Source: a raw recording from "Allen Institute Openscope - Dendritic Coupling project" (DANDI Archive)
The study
Awake head-fixed mice, free to run on a wheel, watch Gabor-patch sequences or natural movies whose learned patterns are sometimes violated, while two depths of visual cortex are imaged at once. The collection was made to test whether coupling between apical dendrites and cell bodies depends on how well visual input matches predictions.

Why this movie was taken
It is one excerpt of many sessions, not chosen for its content, and may be uneventful. Male mouse 656228 (Cux2-CreERT2;Camk2a-tTA;Ai93, 105 days), primary visual cortex, GCaMP6f in layer 2/3 pyramidal neurons (brighter when calcium rises). Left: nominal depth 32 µm, aimed at apical dendrites, may include upper somata. Right: 148 µm, aimed at cell bodies. A bright cell can ghost at the same spot in the other panel. Gabor sequences ('fixed' block, 1.5 s cycle) run throughout; surprise sequences at 7.9-12.1, 28.9-33.1 and 49.9-50.1 s. Mean running was 7 then 2 cm/s in 0-5 s, 2, 16 then 1 in 30-37.5 s, 10 then 9 in 45-50 s, otherwise about 0. 160 frames over 50.12 s, each averaging 3 raw frames (about 0.3 s); motion-corrected and denoised by the authors; fixed contrast set separately per panel; scale not recorded.

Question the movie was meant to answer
Does activity in either plane change with regular or pattern-violating sequences or with running, and how do the two planes compare?

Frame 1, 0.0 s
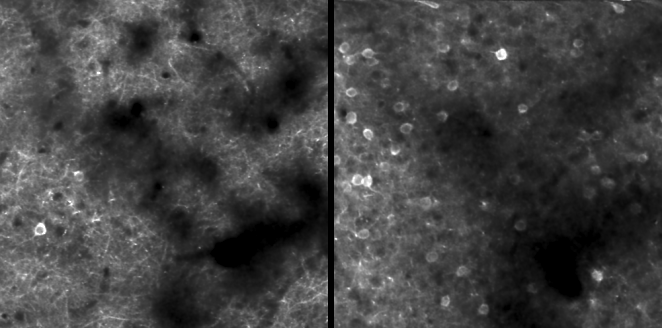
Layer 2/3 pyramidal neurons of primary visual cortex are being sampled at two levels. Their somata, in the deeper plane, sum synaptic input and fire. Their apical dendrites climb toward layer 1, where, from other work, long-range feedback and neuromodulatory inputs arrive alongside local ones. Spikes open voltage-gated calcium channels, and in dendrites NMDA receptors and back-propagating spikes also admit calcium. GCaMP6f reports this within a fraction of a second, so 0.3 s frames capture bursts rather than single spikes. The experiment asks whether running or a violated Gabor sequence alters somatic and dendritic calcium together or separately.

The mouse is running at about 7 cm/s during regular sequences. In the deep plane, most labelled somata are rings around dark nuclei, as expected when the indicator stays in the cytoplasm; some show a proximal process. One soma is far brighter and nearly filled, and a touching pair is also bright: they may be firing, or simply express more indicator. The shallow plane is a mesh of fine processes, probably apical tufts mixed with axons, plus a few ring-shaped upper somata. Blood vessels probably cast the dark gaps, where weak signal does not mean silent neurons. This single frame sets a reference, not an activity level.

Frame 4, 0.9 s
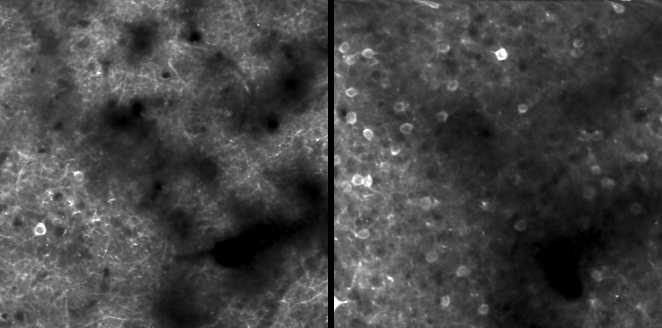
A few layer 2/3 neurons fire in separate bursts while most neighbours stay near rest, and the tissue between them brightens slightly in both planes. The brightest deep soma dims toward an ordinary ring by 0.6 s, then brightens again by 0.9 s. Calcium from one burst is probably being pumped out and buffered before a second burst reopens voltage-gated channels. A soma beside the large vessel shadow only fades, while another at the edge of the field brightens from 0.6 s and is strong at 0.9 s. Such sparse firing is typical of layer 2/3, where inhibition keeps most pyramidal cells below threshold. Quiet-looking cells may still spike: in this mouse line, imaging at population scale often detects under 10% of single spikes (PMC8060029).

The first note's doubt narrows: the brightest soma was active, whereas the steady touching pair more likely has high expression or resting calcium.

The diffuse rise is only a few percent, slightly larger in the deep plane, and no single dendrite stands out. It may sum weak activity in many fine processes. Less than one 1.5 s cycle has passed and the mouse is running throughout, so neither can be credited.

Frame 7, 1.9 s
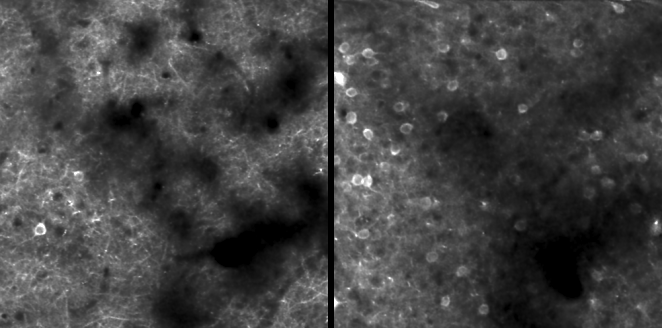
Activity passes between individual layer 2/3 neurons on top of a small, brief rise across the deep tissue. The soma that restarted at 0.9 s peaks at 1.3 s, bright enough to hide its nucleus, and is close to a ring again by 1.9 s, suggesting its burst ended and calcium was cleared. Deep background signal also peaks at 1.3 s, several percent up, and is mostly back by 1.9 s; the shallow rise is about half as large. Many weakly active processes could produce this, and the mouse is running.

As the first soma peaks, one at the field's edge begins to brighten and stays very bright through 1.9 s, probably because it keeps firing. Small paired structures in the deep plane brighten with it. The edge cell that lit up at 0.9 s fades.

The first soma's two bright phases lie a little over a second apart, close to the 1.5 s Gabor cycle, but two bursts cannot establish a response to one pattern.

At 1.9 s a small shallow spot and a deep structure near the same border peak together. They are offset, so this is not a ghost at the same place; they may be parts of one neuron, but this needs to be seen again.

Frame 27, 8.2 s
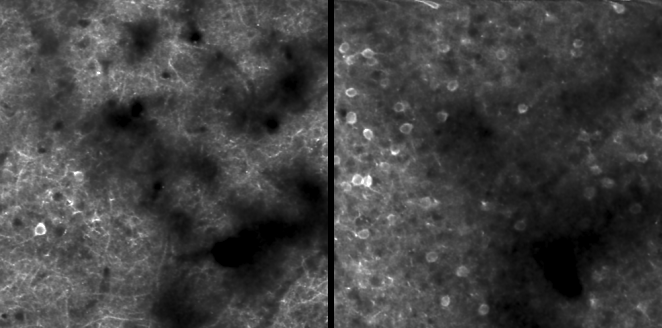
Layer 2/3 quietens as the early bursts end, but one small group of processes becomes active in both planes together. At 4.1 to 4.4 s and again at 5.4 to 5.7 s, a patch of fine processes beside a bright crescent-shaped deep soma brightens with two short stretches in the shallow mesh, one almost above it and one farther away. The shallow stretches reach most of their peak a frame before the deep patch. They are not at the same spot, so ghosting does not explain them. One neuron's dendrites crossing both planes could, with thin branches filling with calcium faster, although co-active neighbours are possible.

The soma that fired twice keeps dimming to about 4 to 5 s, then stays faint. The bright edge soma has largely faded by 2.8 s and is gone by 4.1 s. Such decays fit spiking stopping while pumps remove calcium and GCaMP6f releases it. A soma near the large vessel shadow brightens modestly at about 3.8 s.

In the shallow plane a short row of beads also lights briefly at 4.4 to 4.7 s.

The mouse slows to a stop, so lower arousal may contribute to the quiet. The violating sequence is only 0.3 s old, with no evident response yet.

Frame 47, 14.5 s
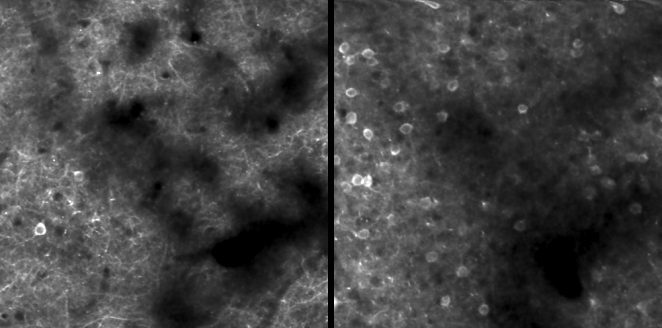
Layer 2/3 becomes its quietest of the movie so far during the violating sequences, so surprise produces no shared somatic or dendritic rise. Deep somata show almost no flares between 8.5 and 11.7 s, and background signal drifts within a few percent and ends slightly low. A surprise signal confined to a few cells or too weak for this indicator remains possible. The mouse is still, so running cannot be boosting or masking a response.

The main event during the violation is shallow: a short process at the field's edge brightens at 9.8 s and fades within about 0.3 s. It flares again at 14.2 s with regular sequences back, so it is not specific to surprise.

In the deep plane, a structure cut by that same edge jumps in brightness between 12.0 and 12.3 s, right as the violation ends, then fades and partly re-lights at 14.2 s. A soma near the edge fires at 13.6 to 13.9 s and is close to an ordinary ring by 14.5 s. A structure at the opposite edge lights up at 13.6 s and is again visible at 14.5 s. One occurrence each cannot separate a response to the pattern's return from spontaneous firing.

The wider mesh and upper soma hold steady.

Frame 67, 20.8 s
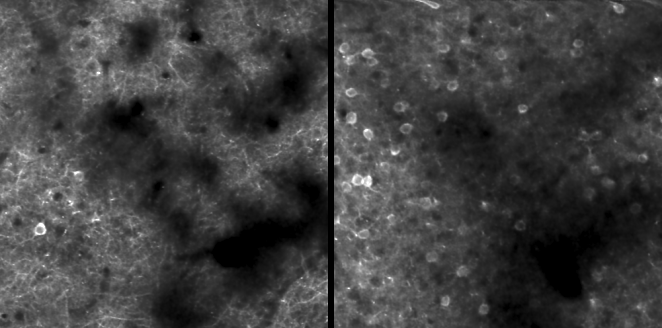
Sparse firing continues in layer 2/3 while the mouse stands still and regular sequences run, with different cells taking brief turns. Near the large vessel shadow, a dim soma brightens sharply at 15.4 s and is back to a faint ring by 16.7 s, probably a short burst followed by calcium clearance. The neuron that burst twice at the start brightens weakly at 15.8 to 16.1 s, its first sign of firing since then, and another soma flares at 17.0 s.

At 17.7 s a deep soma lights up with the process rising from it, peaks at 18.0 s and has largely dimmed by 18.6 s. Small paired structures just beyond the process brighten at 18.0 s and may be its branches. Back-propagating spikes would explain this shared rise of soma and dendrite, but 0.3 s frames cannot show which led.

The shallow plane is not silent then. The process patch beside the crescent-shaped soma and its shallow partner brighten weakly at 17.7 s, supporting their pairing, and a separate shallow segment flares at 18.0 s. That segment lies far across the field from the firing soma, so a common origin is unlikely to be shown by timing alone. At 20.8 s a structure at the field's edge brightens.

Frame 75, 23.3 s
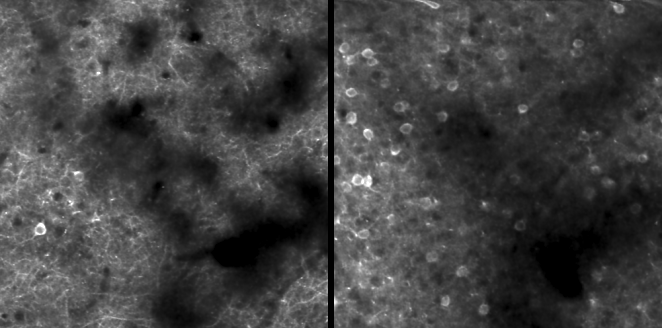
Brief, local calcium signals still punctuate a quiet layer 2/3 population while the mouse stands still and regular sequences run. The structure at the field's edge that was bright at 20.8 s has faded by 21.8 s. A compact spot among the deep somata is visible by 21.4 s, peaks near 21.8 s and is well down by 22.1 s. It is much smaller than a soma and lacks a dark nucleus, so it may be an apical dendrite rising through this plane from a cell below. A thin dendrite's high surface-to-volume ratio would help clear calcium quickly.

In the shallow plane, the short edge process that flared at 9.8 and 14.2 s brightens again at 21.8 s, more strongly, and is gone by about 22.4 s. Its repeated, isolated flares suggest a real branch or axon with its own intermittent input. It lies far across the field from the deep spot, so their shared timing is probably chance. A deep structure at the same edge peaks about 1 s later, at 22.7 s, and is dimmer by 23.3 s; the lag argues against the two being one compartment or a ghost. The rest of the mesh stays steady.

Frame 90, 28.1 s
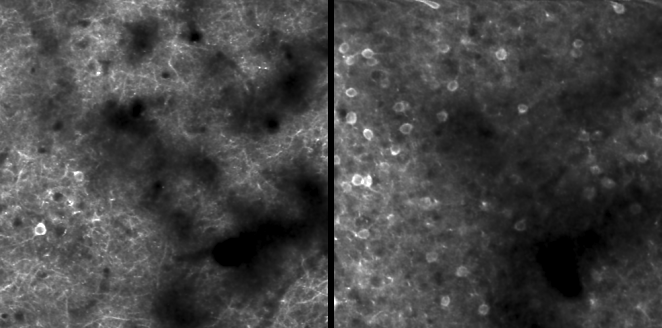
Layer 2/3 stays mostly quiet with the mouse still until about 27.4 s, when diffuse signal begins to rise in both planes. By 28.1 s each is roughly a tenth above its 27.1 s low. The rise is uneven across the field and blood-vessel shadows stay dark, so it probably sums weak calcium in many processes rather than one tuft. It starts before the next violation at 28.9 s and without running, so neither can be its cause.

In the shallow plane, the short beaded row that lit briefly at 4.4 s brightens again at 24.0 s beside a vessel shadow, with other spots nearby. It dims, partly renews at 25.5 s, has mostly faded by 27 s and returns at 28.1 s. The beaded form suggests boutons along an axon, though dendritic spines or varicosities remain possible. Repeated episodes fit renewed spiking, since GCaMP6f would normally fade well within four seconds of a single burst. The shallow edge process also flares at 27.7 s.

In the deep plane, the neuron that burst twice at the start brightens clearly at 28.1 s, probably as a new burst begins during the diffuse rise. Most neighbouring somata show no comparable flare.

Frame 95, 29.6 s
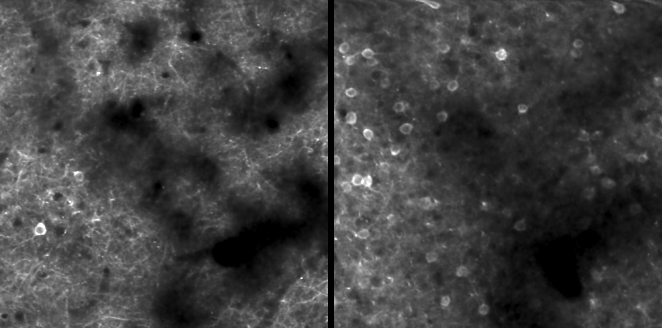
One layer 2/3 neuron fires two bursts while a broad, modest rise crosses both planes and then subsides. The deep soma flagged at 28.1 s, the same neuron that burst at the start, peaks at 28.4 s, fades to a faint ring by 29.0 to 29.3 s, then flares at 29.6 s brightly enough to partly fill in its nucleus. The fall suggests a short burst with efficient calcium clearance; the abrupt return points to fresh spiking.

The diffuse signal peaks with the first burst, 7 to 8% above its usual level in both planes, and has gone by 29.6 s. The second burst therefore comes without it. The rise began before the violation at 28.9 s and decays through its first moments, which argues against surprise; the mouse's mean speed is zero.

The second burst comes about 0.7 s into the violating sequence. The first begins by 28.1 s, roughly one 1.5 s cycle earlier and so at a similar phase of a regular sequence. The cell may prefer an element common to both, although two bursts could still be coincidence.

In the shallow plane, the beaded row brightens strongly at 28.4 to 28.7 s, then weakens, supporting renewed activity. No single tuft stands out from the mesh.

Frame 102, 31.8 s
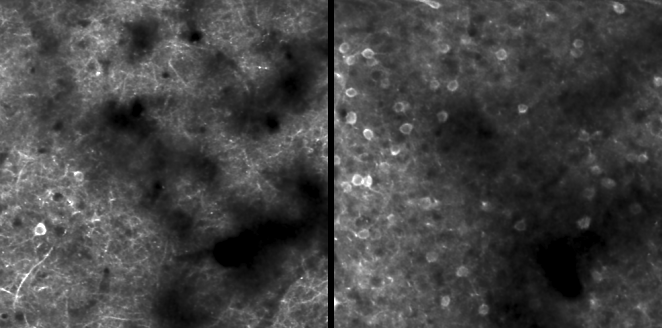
A stretch of dendrite in the shallow plane takes up calcium along its length, the longest continuous dendritic event there so far. Its continuous, branching form suggests an apical branch rather than a beaded axon. It is faint at 31.5 s and bright at 31.8 s. Back-propagating spikes or a local dendritic spike could open its calcium channels. A deep soma near the large vessel shadow brightens at the same moment, but far across the field, so their link is unproven. The structure at the matching edge of the deep plane rises a frame earlier and has fired alone before, so it is not simply a ghost. The edge soma active at 1.9 s also begins to brighten.

Shortly before, at 30.9 to 31.2 s, the deep patch beside the crescent-shaped soma and its two shallow partners brighten together as they did at 4 to 6 s. That repeat, away from running and in a different sequence type, supports a lasting link across planes.

The cell that burst at 29.6 s does not fire again about 1.5 s later, so it is not driven on every cycle. A neuron beside the touching pair saturates at 30.9 s and has largely dimmed by 31.2 s.

Diffuse signal starts to climb in both planes at 31.8 s. All this falls within the violation, but running may also be starting, so the two are confounded.

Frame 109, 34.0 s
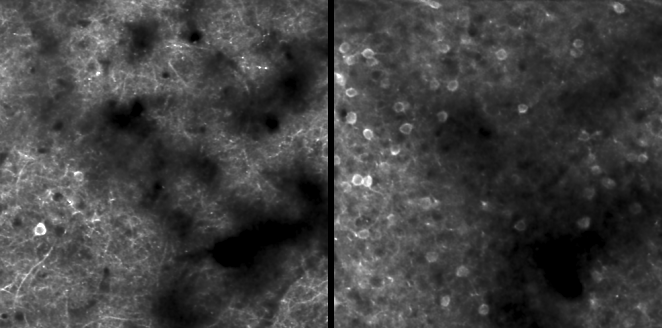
Local calcium signals multiply in both planes around the onset of running, with a brief broad rise as well. At 32.2 s diffuse signal peaks at 7 to 8% above usual in both planes; the deep plane falls back within a second, while the shallow plane peaks again at 33.4 s and both are at or below baseline by 34.0 s. The dendritic branch peaks at 32.2 s, dims, then brightens more strongly at 33.4 s and has mostly faded by 34.0 s. Its calcium entry came in two episodes about 1.3 s apart. The bright upper soma near its end rises modestly at 32.5 to 33.4 s.

In the shallow plane, the beaded row intensifies from 32.8 s and more dots and neighbouring beaded processes brighten with it through 34.0 s. These may be axons of layer 2/3 neurons firing repeatedly.

Deep somata still take individual turns. The one near the vessel shadow peaks at 32.2 s and stays elevated until 33.7 s, overlapping the dendrite's activity. Another fires at 32.5 to 32.8 s. The edge soma seen active in the first running period is very bright by 33.1 to 33.7 s.

The violation ends at 33.1 s within the running period, so arousal, surprise, the return of the regular pattern and chance all remain possible.

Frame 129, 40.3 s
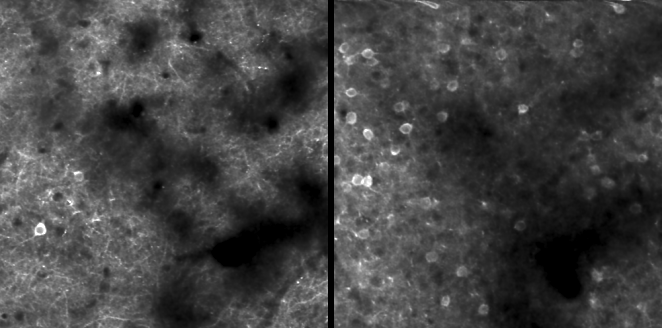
Layer 2/3 returns to sparse firing as running ends and regular sequences continue. Diffuse deep signal now sits a few percent below its usual level, consistent with falling arousal, though one bout cannot show that. The edge soma active in the first running period brightens again at 34.4 s, is fading by 35.0 s and is gone by 36.3 s. A cell touching a brighter neighbour flares at 35.0 s.

The neuron that burst at the start and at 28.4 and 29.6 s flares at 37.2 s and is back to rest by 38.1 s. It begins at about the same phase of the 1.5 s cycle as before, now in a regular sequence and after running has largely stopped. This strengthens the case for a preferred pattern, with failures on most cycles. Another soma is modestly brighter at 40.0 to 40.3 s, when the soma beside the large vessel shadow also begins to brighten.

In the shallow plane, the dendritic branch brightens once more at 36.6 s, about a third as strongly as at its peak, without a deep soma flaring at that moment. It then fades into the mesh. The beaded processes quieten gradually but begin to brighten again by 40.3 s while the mouse is still, so running is not required for their activity.

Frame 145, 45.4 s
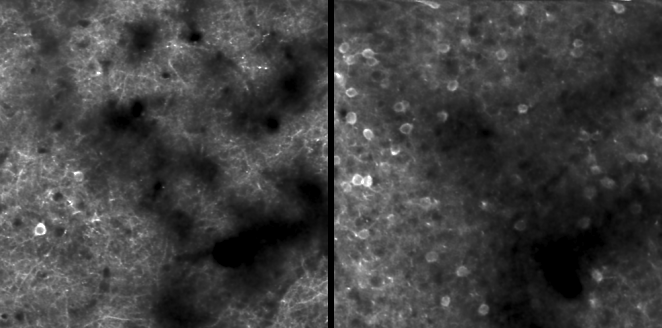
Axon-like processes in the shallow plane become active repeatedly while the mouse is still, and layer 2/3 somata keep firing in turn. The beaded row and the processes around it brighten at 40.7 s and again at 42.2 s, when some reach the strength they had during running. They renew at 45.1 to 45.4 s, as the next running period is due, but no more strongly. Running therefore is not needed to drive them, and the next violation is over four seconds away.

In the deep plane, the soma beside the large vessel shadow flares at 40.7 s. One of the small paired structures brightens at 41.9 s and more strongly at 43.5 s. The modestly bright soma from 40.3 s fires again, harder, at 43.2 s, when a short shallow process at the same edge also brightens; they are apart and match only once, so a link is doubtful.

The edge soma that was active in both earlier running periods is bright from 43.8 to 45.4 s. Its firing begins in a window whose mean speed is about zero, so it may anticipate movement or simply be independent of it.

Diffuse signal rises by about 4 to 6% near 42.9 s in both planes and at 44.8 s mainly in the deep one, small changes without running.

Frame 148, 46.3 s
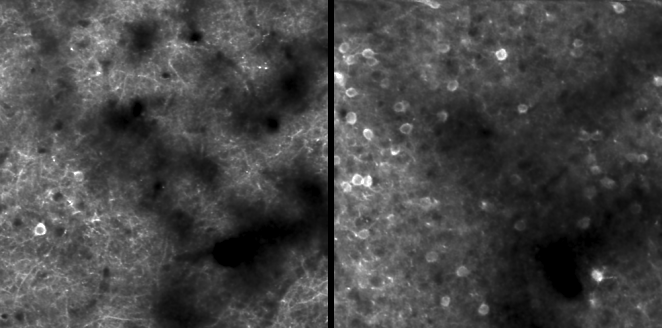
Two layer 2/3 neurons fire as the mouse runs, and diffuse signal rises across the deep plane with them. The soma beside the large vessel shadow is brightening by 45.4 to 45.7 s and is very bright by 46.0 s, with a thin process leaving it lit too. Back-propagating spikes probably carry calcium entry into this dendrite. A distant soma, an ordinary ring at 45.7 s, flares at 46.0 s. This is the neuron that burst at the start, at 28.4 and 29.6 s and at 37.2 s, and it again begins at a similar phase of the Gabor cycle. Both are still bright at 46.3 s. The edge soma dims at 45.7 to 46.0 s and brightens again at 46.3 s, suggesting renewed firing.

Between 45.7 and 46.3 s deep background climbs from about 2% below to nearly 10% above its usual level, its largest rise so far, and the shallow plane rises by about half as much. This suggests weak activity in many processes at once, although most visible somata do not flare.

In the shallow plane, the bead chain and many dots fade by 46.0 s; the short row starts to recover at 46.3 s. Running may have recruited this activity, but the repeating neuron has also burst at rest.

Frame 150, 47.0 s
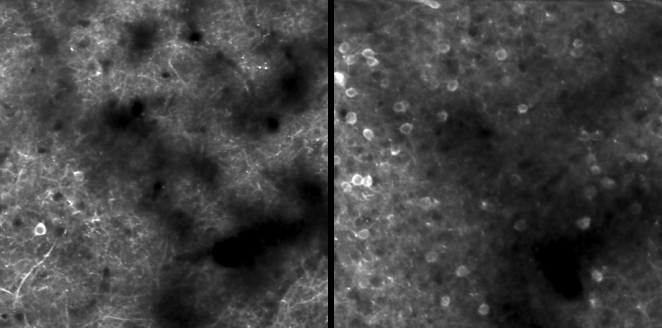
The same shallow dendrite that took up calcium at 31.8 and 33.4 s does so again, with the mouse running. The process, at rest at 46.3 s, is bright at 46.6 to 47.0 s along the same course and side branch, about half as strongly as at its earlier peak. Back-propagating spikes or a local dendritic spike could explain it. No violation is on screen, so surprise is not required.

A deep soma near the vessel shadow that rose with the dendrite at 31.8 s brightens with it once more. The pairing is imperfect: that soma has fired without the dendrite (3.8 and 38.1 s) and the dendrite without it (36.6 s), and they lie far apart. A shared drive, such as arousal, could recruit both. The bright upper soma near the dendrite's end does not change this time, which argues against it as the parent.

The repeating burst neuron is almost a ring again by 47.0 s. The soma beside the vessel shadow dims and its process fades, consistent with clearance after a burst. The edge soma peaks at 46.6 s, when a cell beside the touching pair also flares and some beads brighten again. The diffuse rise is mostly over by 47.0 s.

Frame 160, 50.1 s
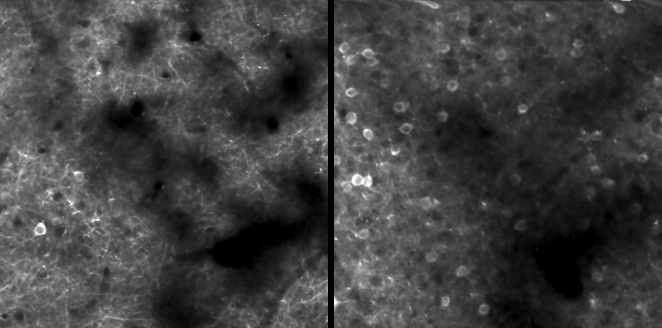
Layer 2/3 ends the movie with single cells and short process stretches active in turn, while running is expected to continue almost to the end. The long dendrite has lost its signal by 47.6 s. At 47.9 s a cluster of spots and short segments brightens nearby in the shallow plane, including the segment that flared at 18.0 s, and is gone or nearly so by 48.5 s. This is probably brief calcium entry into a few branches or axons.

One soma of the touching pair then saturates at 48.5 s, hiding its nucleus, and is a bright ring again by 49.2 s. High expression may still explain its bright resting state, but this cell also fires. The edge soma, dimmer at 48.5 s, lights up again at 49.2 s, so it has now fired repeatedly through this running period as in the two before. One of the small paired structures flares at 49.5 s and fades.

At 49.8 to 50.1 s the small shallow spot near the border that appeared at 1.9 s returns, and the deep structure that peaked with it then brightens weakly at 50.1 s. A second joint appearance makes a shared neuron more plausible. The spot starts at about the time the final violation begins (49.9 s), too late to judge a response.

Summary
Layer 2/3 pyramidal somata sum synaptic input and spike, and the spikes open calcium channels. Their apical dendrites also admit calcium through back-propagating or local dendritic spikes. GCaMP6f reports both, as averages over about 0.3 s, and misses most single spikes at this scale.

Firing was sparse, but the same few elements kept returning. One deep neuron burst at 0.0, 1.3, 28.4, 29.6, 37.2 and 46.3 s, with weak events at 15.8 to 16.1 and 44.8 s. An edge soma was active at 1.3 to 2.5, 31.8 to 35.3 and repeatedly from 43.8 s. A deep patch of processes and two shallow stretches lit together near 4, 5.5 and 31 s. One shallow dendrite admitted calcium at 32.2, 33.4, 36.6 and 46.6 to 47.0 s. Shallow beads were active at 4.4 s, from 24.0 s on and off, and most strongly near 33 and 42 s. Between these, diffuse signal rose by about 7 to 10%, in both planes at 28.4 and 32.2 s, and mainly in the deep plane at 1.3 and 46.3 s.

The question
Regular sequences: neither plane as a whole followed the 1.5 s cycle detectably. The same measure did show a rhythm near that period in another recording of this collection, from a mouse running fast.

Violations: the first, at rest, was the quietest stretch for deep cells. The second coincided with the start of running, so its events cannot be assigned; the broad rise at 28.4 s began before it. The third starts too late.

Running: three to four times as many sites were active on average in running periods as at rest (deep 3.8 against 1.1, shallow 2.2 against 0.6), and the edge soma was nearly silent outside them. In other work, visual responses of V1 pyramidal neurons increase during locomotion (PMC5030095). With three bouts, one overlapping a violation, this is moderate evidence only. Beads, the repeating neuron and a diffuse rise also appeared at rest.

Planes: whole-cell flares dominate below, local branches and beads above. Diffuse signal rises and falls largely together. A few shallow and deep elements brighten together, but no dendrite was traced to a soma, so somatodendritic coupling is suggested rather than shown.

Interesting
1. The repeating neuron's seven bursts with a visible onset all begin within about the same half-second of the 1.5 s cycle, in regular and violating sequences, at rest and when running, yet on few cycles. It may prefer one image, unreliably. Identity is fairly sure; tuning is unsure, because it is one of many cells and pooled onsets show no clear phase. Aligning its full-rate trace to Gabor frames over the session would test this.

2. The deep patch and its two shallow stretches brightened together repeatedly (also weakly at 17.7 s), offset enough to exclude a ghost at the same place. The shallow stretches reached most of their peak about a frame earlier. One neuron's dendrites may cross both planes, with thin branches filling faster or leading. The pairing is fairly sure, the shared cell unsure. A depth stack and faster imaging would test it.

3. The shallow dendrite rose with one distant deep soma at 31.8 and 46.6 s, but each was also active alone. Shared drive during running could explain this better than a single cell, as could chance. Confidence is low. Sparse labelling with a traced soma and tuft, plus NMDA receptor block, would help.

